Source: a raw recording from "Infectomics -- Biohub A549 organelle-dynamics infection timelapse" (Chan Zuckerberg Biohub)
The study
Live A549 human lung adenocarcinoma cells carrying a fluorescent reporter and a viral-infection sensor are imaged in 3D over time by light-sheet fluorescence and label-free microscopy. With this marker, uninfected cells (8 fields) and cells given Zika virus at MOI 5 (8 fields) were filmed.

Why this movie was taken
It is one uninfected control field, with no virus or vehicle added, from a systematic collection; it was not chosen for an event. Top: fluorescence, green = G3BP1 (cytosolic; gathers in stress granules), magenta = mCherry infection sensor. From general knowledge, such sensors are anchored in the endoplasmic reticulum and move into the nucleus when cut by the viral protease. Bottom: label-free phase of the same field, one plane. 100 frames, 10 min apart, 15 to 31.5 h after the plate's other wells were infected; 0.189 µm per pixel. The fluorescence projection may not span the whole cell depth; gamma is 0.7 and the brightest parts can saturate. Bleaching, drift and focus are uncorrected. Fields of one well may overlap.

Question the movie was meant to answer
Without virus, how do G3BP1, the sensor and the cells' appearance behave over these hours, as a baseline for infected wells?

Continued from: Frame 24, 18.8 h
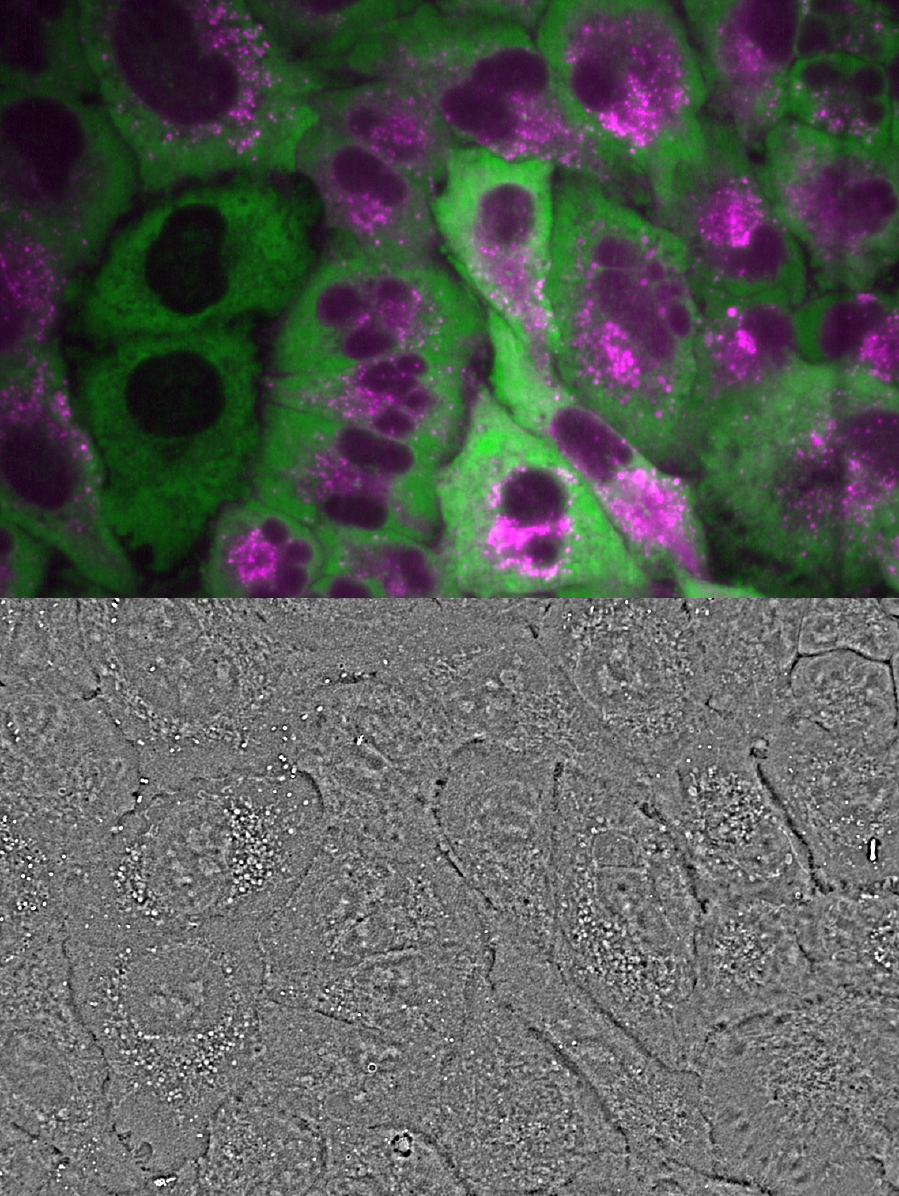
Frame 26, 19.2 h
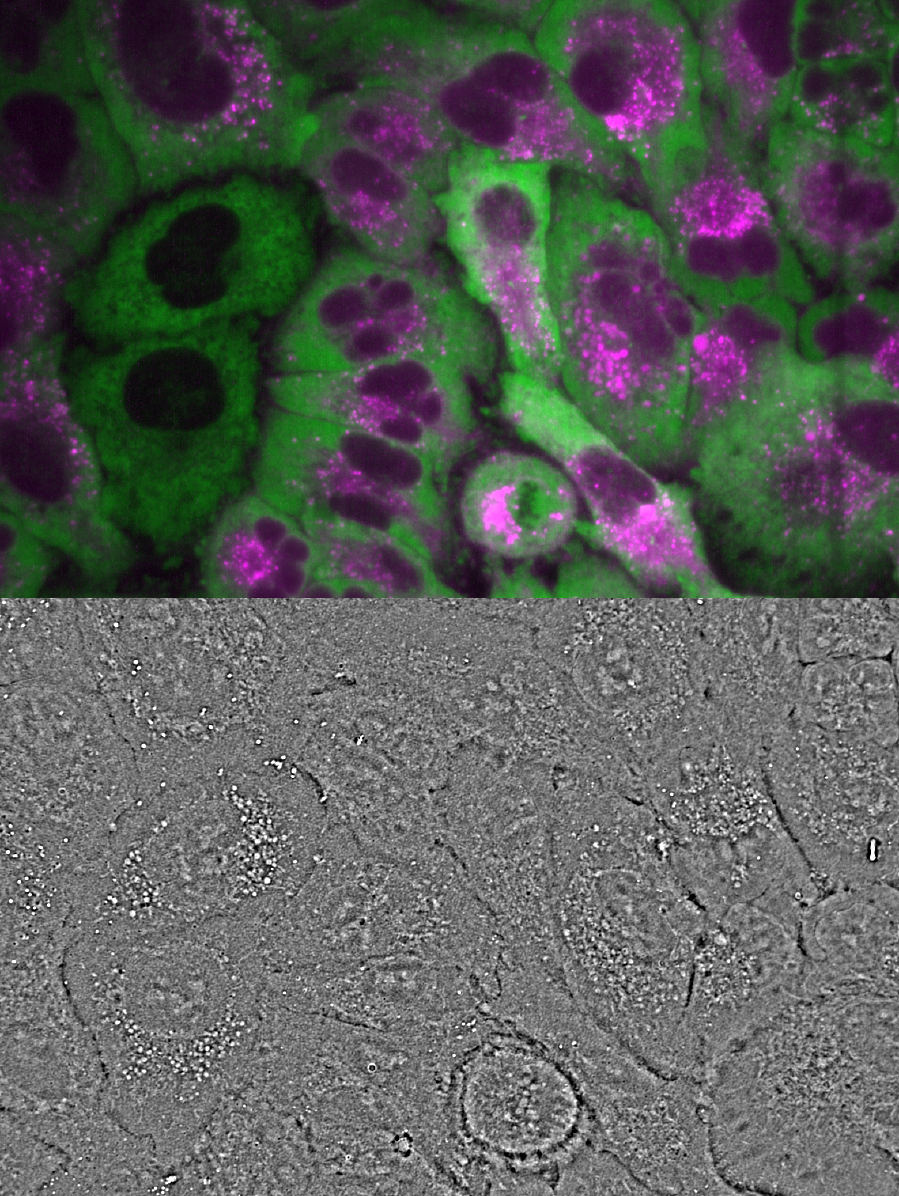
The bright binucleate cell enters mitosis, the second two-nucleus cell here to do so with both nuclei in step. By 19.0 h its unequal nuclei have both lost their boundaries and G3BP1 surrounds one small, irregular exclusion, consistent with envelope breakdown around condensed chromosomes. Ten minutes later the retracting cell is nearly spherical, with a strong phase outline and an elongated central exclusion, probably prometaphase or early metaphase on a shared spindle. Most sensor puncta cluster on one side, so daughters could inherit them unequally. The faint nuclear sensor signal goes with the nuclear boundary: the chromosome region is now less than half as bright as the former nuclei, as expected if a soluble pool has escaped. Diffuse sensor in the cytoplasm does not rise, though, so dilution into a larger volume, rounding and focus may all contribute.

The elongated daughter shortens its trailing end and rounds it off, while its sister extends alongside the large neighbour. The upper daughter of the apparent tripolar division now shows a two-lobed nucleus beneath a broad cap of puncta, consistent with faulty chromosome segregation. G3BP1 still forms no clear granules.

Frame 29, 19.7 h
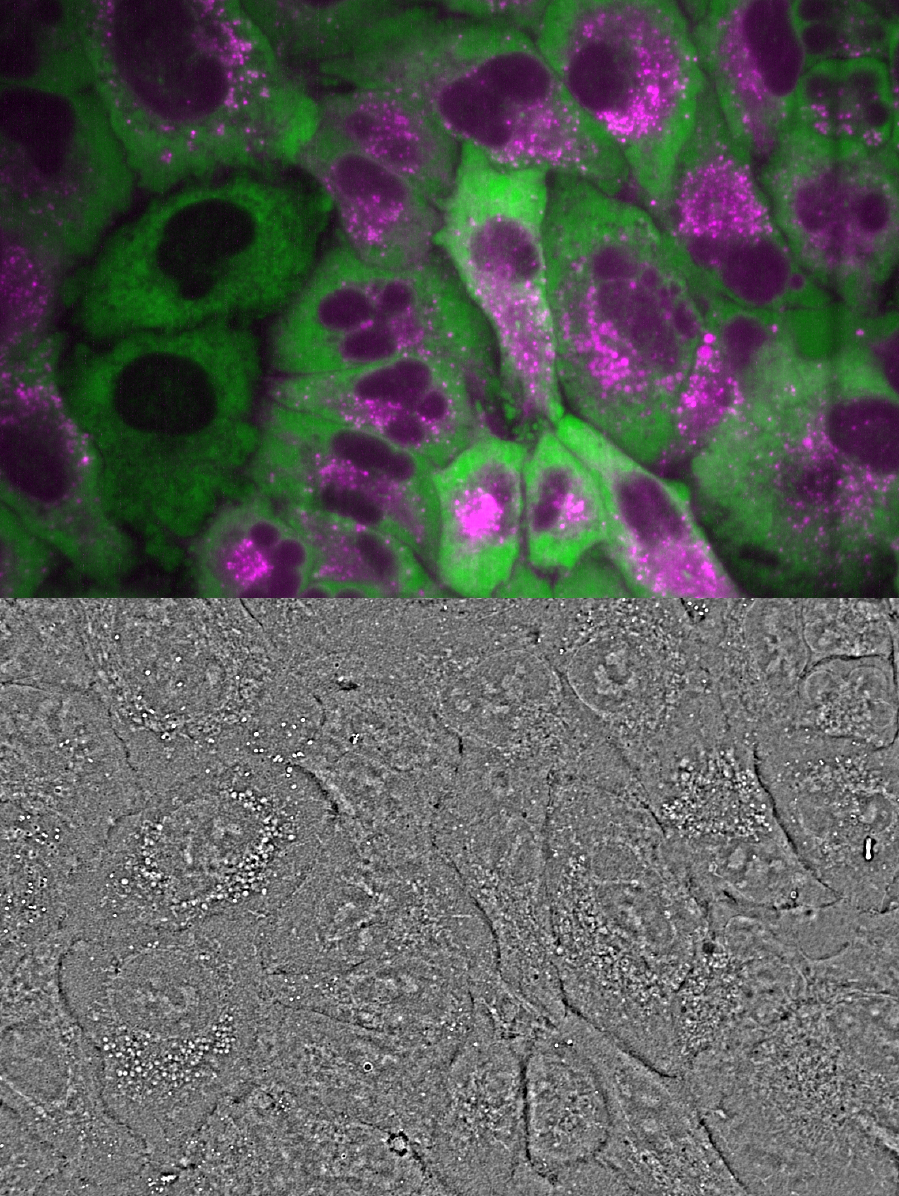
The bright binucleate cell completes mitosis with two daughters in view, so two nuclei need not produce a multipolar division; its chromosomes probably shared one bipolar spindle. Within ten minutes, the sphere becomes two violently blebbing lobes, consistent with cytokinesis. Ten minutes later the blebs are gone, and by 19.7 h both daughters are angular and flat, repeating the rapid recovery of adhesion seen earlier.

The left daughter keeps most of the sensor puncta, as their one-sided position before division suggested. Small, irregular G3BP1 exclusions mark re-forming nuclei. Faint sensor signal is back over them by 19.5 h while the diffuse cytoplasmic signal stays steady, consistent with reimport of a soluble pool, although crowded puncta above such small nuclei would add blur.

Beside them, the elongated daughter's trailing end narrows and its nucleus moves away, while its sister's tip reaches that end. In the upper daughter of the apparent tripolar division, one nuclear lobe enlarges and a tiny exclusion appears alongside, possibly a micronucleus. G3BP1 remains diffuse, without clear stress granules.

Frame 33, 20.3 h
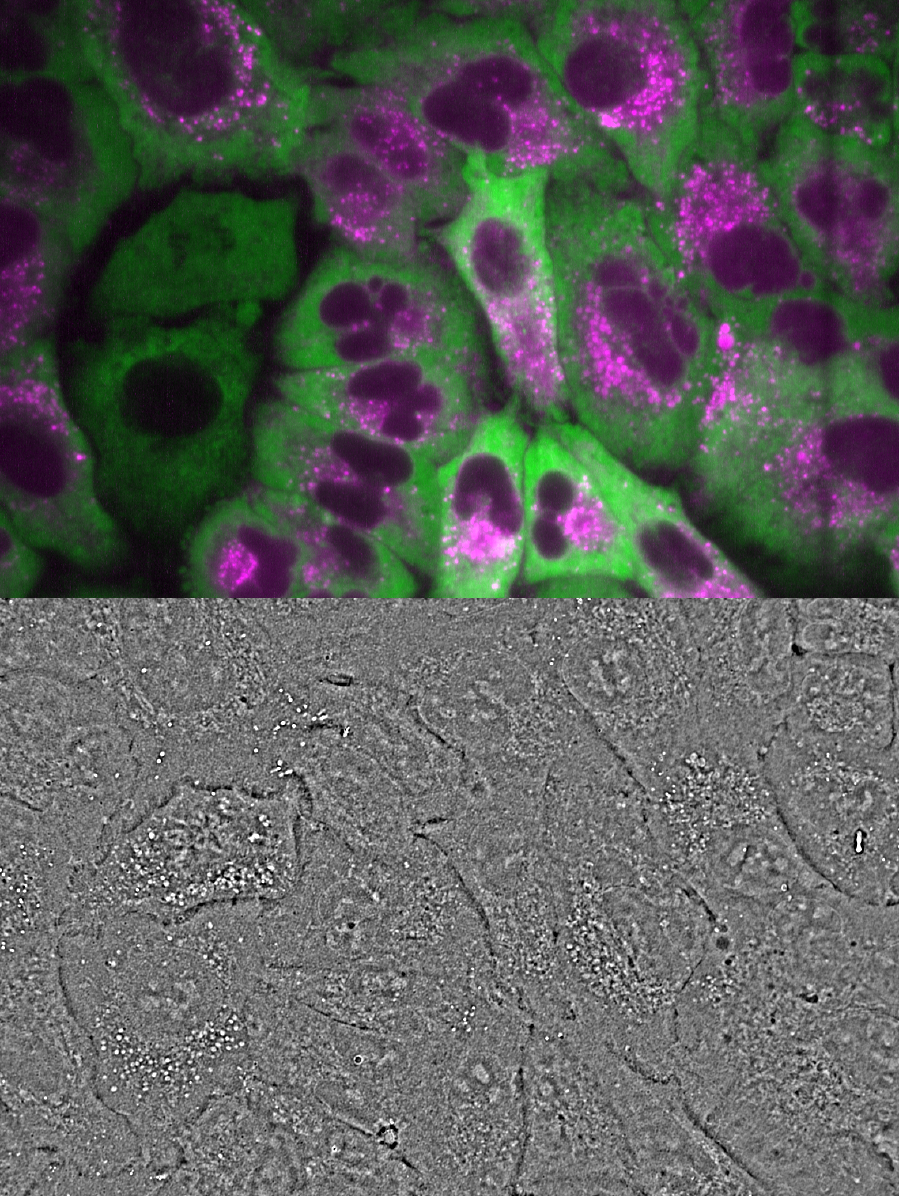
A third kind of cell now appears to enter mitosis: the upper of the two sensor-poor neighbours, with a single nucleus. Its notched nucleus smooths into an oval by 20.2 h, ringed by refractile granules. Ten minutes later, the large G3BP1 exclusion has gone, leaving small irregular ones, as expected if the nuclear envelope has broken down around condensed chromosomes. The cell retracts, gains a strong phase outline and opens gaps around itself. Its lack of sensor suggests that high sensor expression is not what drives these mitoses.

The bright daughters rebuild their nuclei over about half an hour. The left one's curves around its sensor puncta, perhaps indented by the centrosomal region; the right one's becomes two rounded lobes or nuclei, so a bipolar division need not restore a single smooth nucleus. In the upper daughter of the apparent tripolar division, the main nucleus rounds into an oval, while the tiny neighbouring exclusion persists, strengthening the micronucleus reading. G3BP1 remains diffuse, without clear stress granules.

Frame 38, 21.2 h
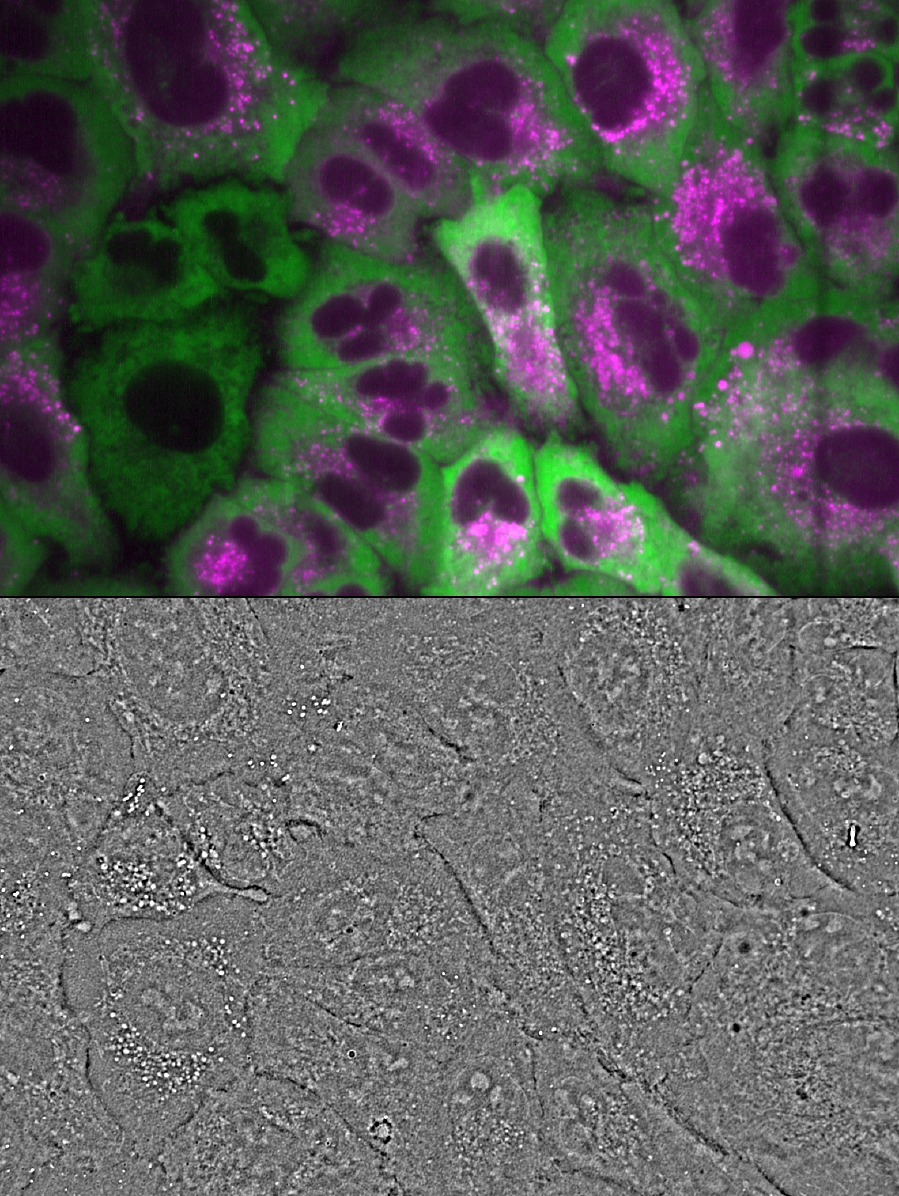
The sensor-poor cell completes mitosis, confirming the earlier reading. Ten minutes after its nuclear boundary disappeared, it is a sphere whose bar-shaped G3BP1 exclusion suggests a metaphase plate seen edge-on. By 20.8 h it is two blebbing lobes, consistent with cytokinesis about 30 minutes after apparent envelope breakdown. At 21.0 h the daughters are flat and meet along a straight border.

Their G3BP1 exclusions widen into lobed or paired nuclei by 21.2 h, so a mother with one nucleus can also yield irregular ones, perhaps because chromosomes were enclosed before gathering fully. Both inherit refractile granules and lack evident sensor, so dividing and rebuilding nuclei do not require high sensor expression.

The undivided neighbour's granules spread from a one-sided cap to a ring around its intact nucleus, probably by motor-driven transport. Near the right-hand nucleus, the large sensor spot gives way to several rounder bodies, at least one still matching a dark phase body, consistent with endolysosomes or aggregates. G3BP1 remains diffuse, without clear stress granules.

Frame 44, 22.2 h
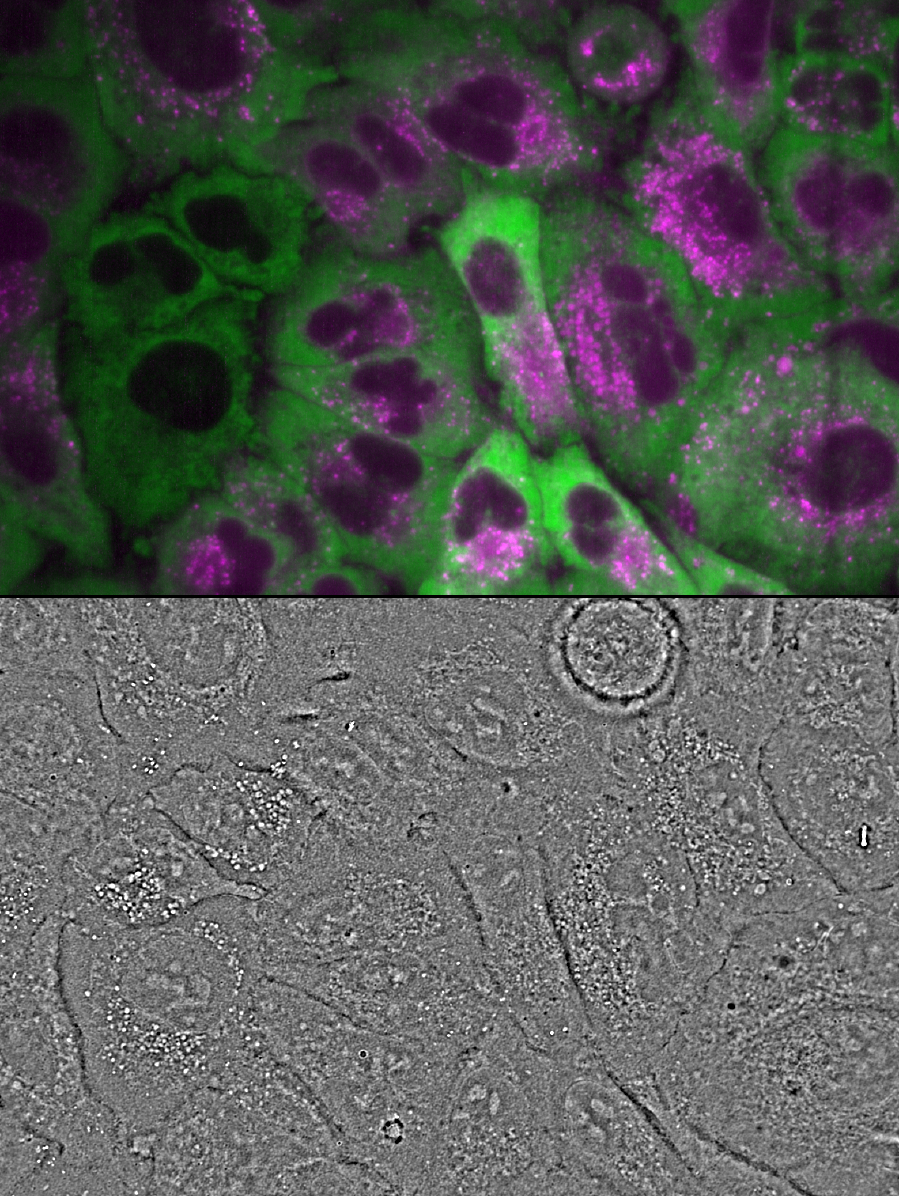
Another single-nucleus cell, near the top of the sheet, appears to enter mitosis, this time with abundant sensor. Puncta tighten around its smooth nucleus before the large G3BP1 exclusion abruptly disappears between 21.7 and 21.8 h, consistent with nuclear envelope breakdown. The cell pulls in its edges and becomes a sphere by 22.0 h, probably through actomyosin contraction and weakened adhesion. At 22.2 h it remains undivided: puncta surround a central region from which the diffuse sensor signal is also excluded, where chromosomes and spindle probably lie. This fits prometaphase or metaphase; death has not been excluded.

The sensor-poor daughters gather their refractile granules into compact clusters beside well-bounded nuclei, while their neighbour's ring returns toward a one-sided cap, so that spreading was reversible positioning. Along the border of the large right-hand cell, the bright sensor bodies diminish, but one still matches a dark phase body; they trace back to the lower daughter of the apparent tripolar division, which overlaps that border. G3BP1 remains diffuse, without clear stress granules, and still reports no stress response to crowding or mitotic rounding.

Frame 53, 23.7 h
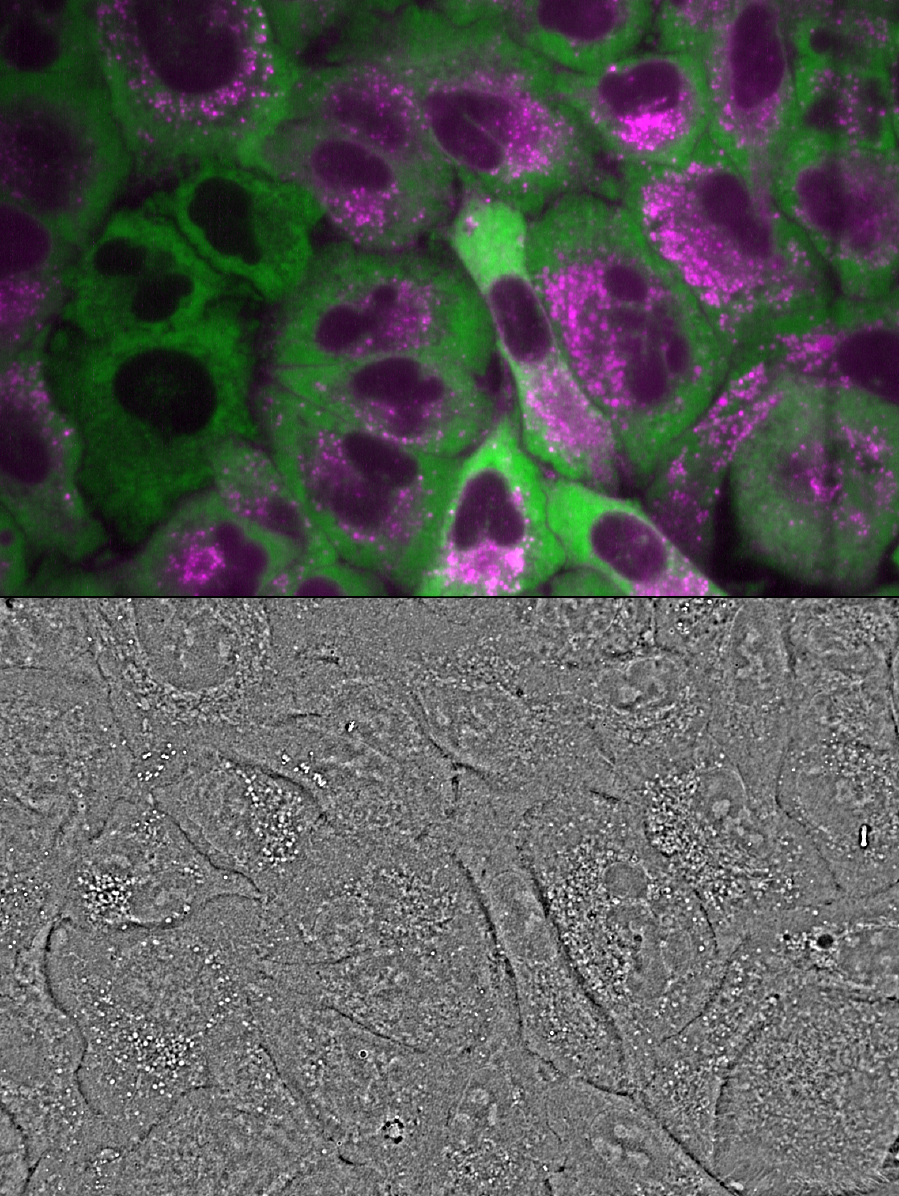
The sensor-rich cell at the top completes mitosis, which excludes death: by 22.3 h it is two blebbing lobes, and by 23.0 h its daughters are flattening around clear nuclei. The lower daughter packs its abundant puncta into a one-sided cap against a lobed nucleus.

The large right-hand cell now probably enters mitosis. Its smooth nucleus stays sharply bounded through 23.3 h, but by 23.7 h this exclusion is gone, G3BP1 has flooded its place and scattered puncta surround an irregular centre, consistent with envelope breakdown. The cell retracts, baring a gap and fine phase strands, probably retraction fibres. The arc of puncta along its edge and the dark, sensor-rich body remain outside, as expected if they belong to the overlapping neighbour.

The right bright daughter's two-part nucleus becomes an oval with a faint internal line, favouring connected lobes that smooth out around a fold. G3BP1 still shows no clear granules.

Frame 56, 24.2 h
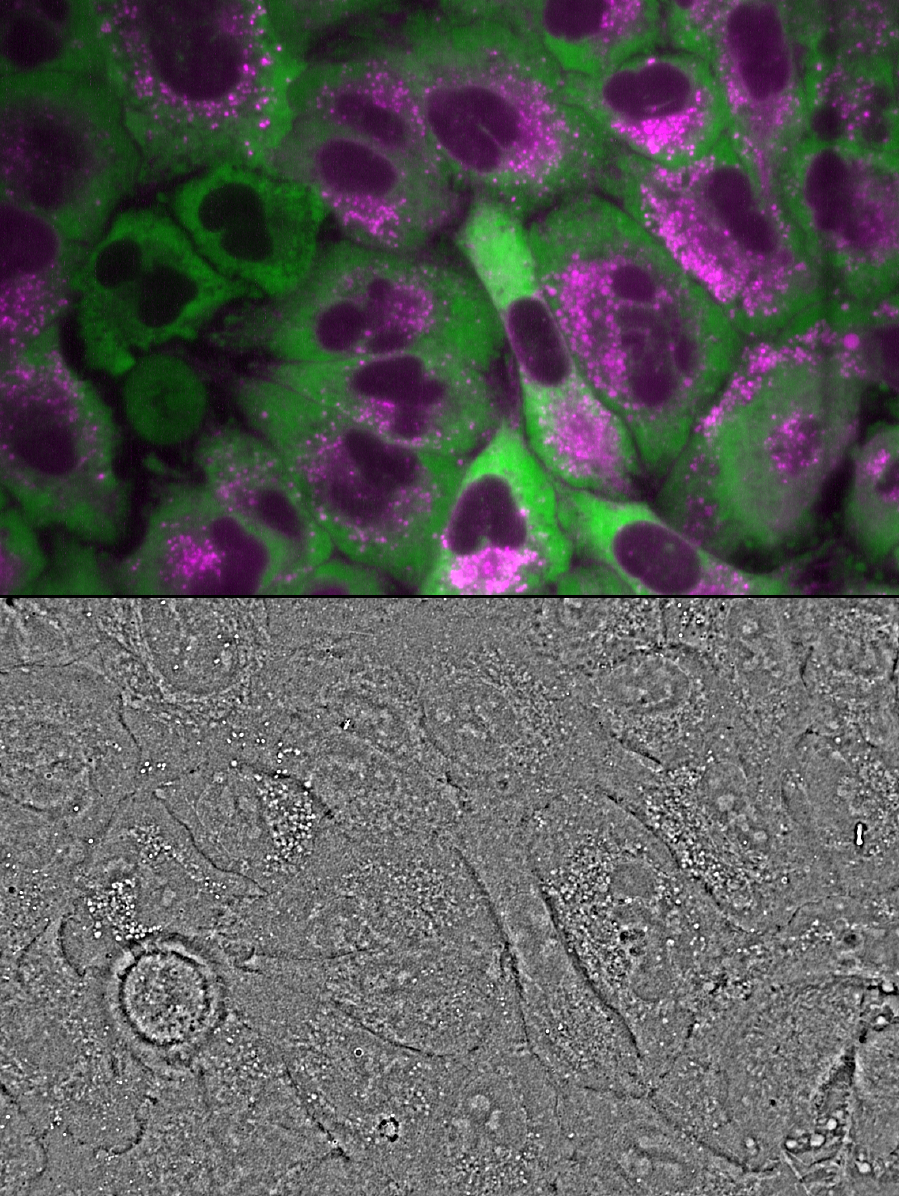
The large right-hand cell completes mitosis, confirming the envelope-breakdown reading. By 23.8 h it is a sphere with an elongated G3BP1 exclusion, probably the metaphase plate; at 24.0 h a furrow separates two exclusions, consistent with late anaphase chromosomes, and puncta lie in both halves. Ten minutes later the left daughter has spread back over most of the bared gap, its puncta clustered centrally, with rounded phase bodies, probably residual blebs, along the new border. The arc of puncta and large sensor body stayed put as the mother rounded away, so they do belong to the neighbour.

The undivided sensor-poor cell now appears to enter mitosis too. Its large nuclear exclusion nearly fills with G3BP1 by 23.8 h, as expected after envelope breakdown; it then pulls in unevenly and becomes a small sphere by 24.2 h, leaving gaps and strands. Its division is not yet visible, so death remains possible. G3BP1 stays free of clear granules.

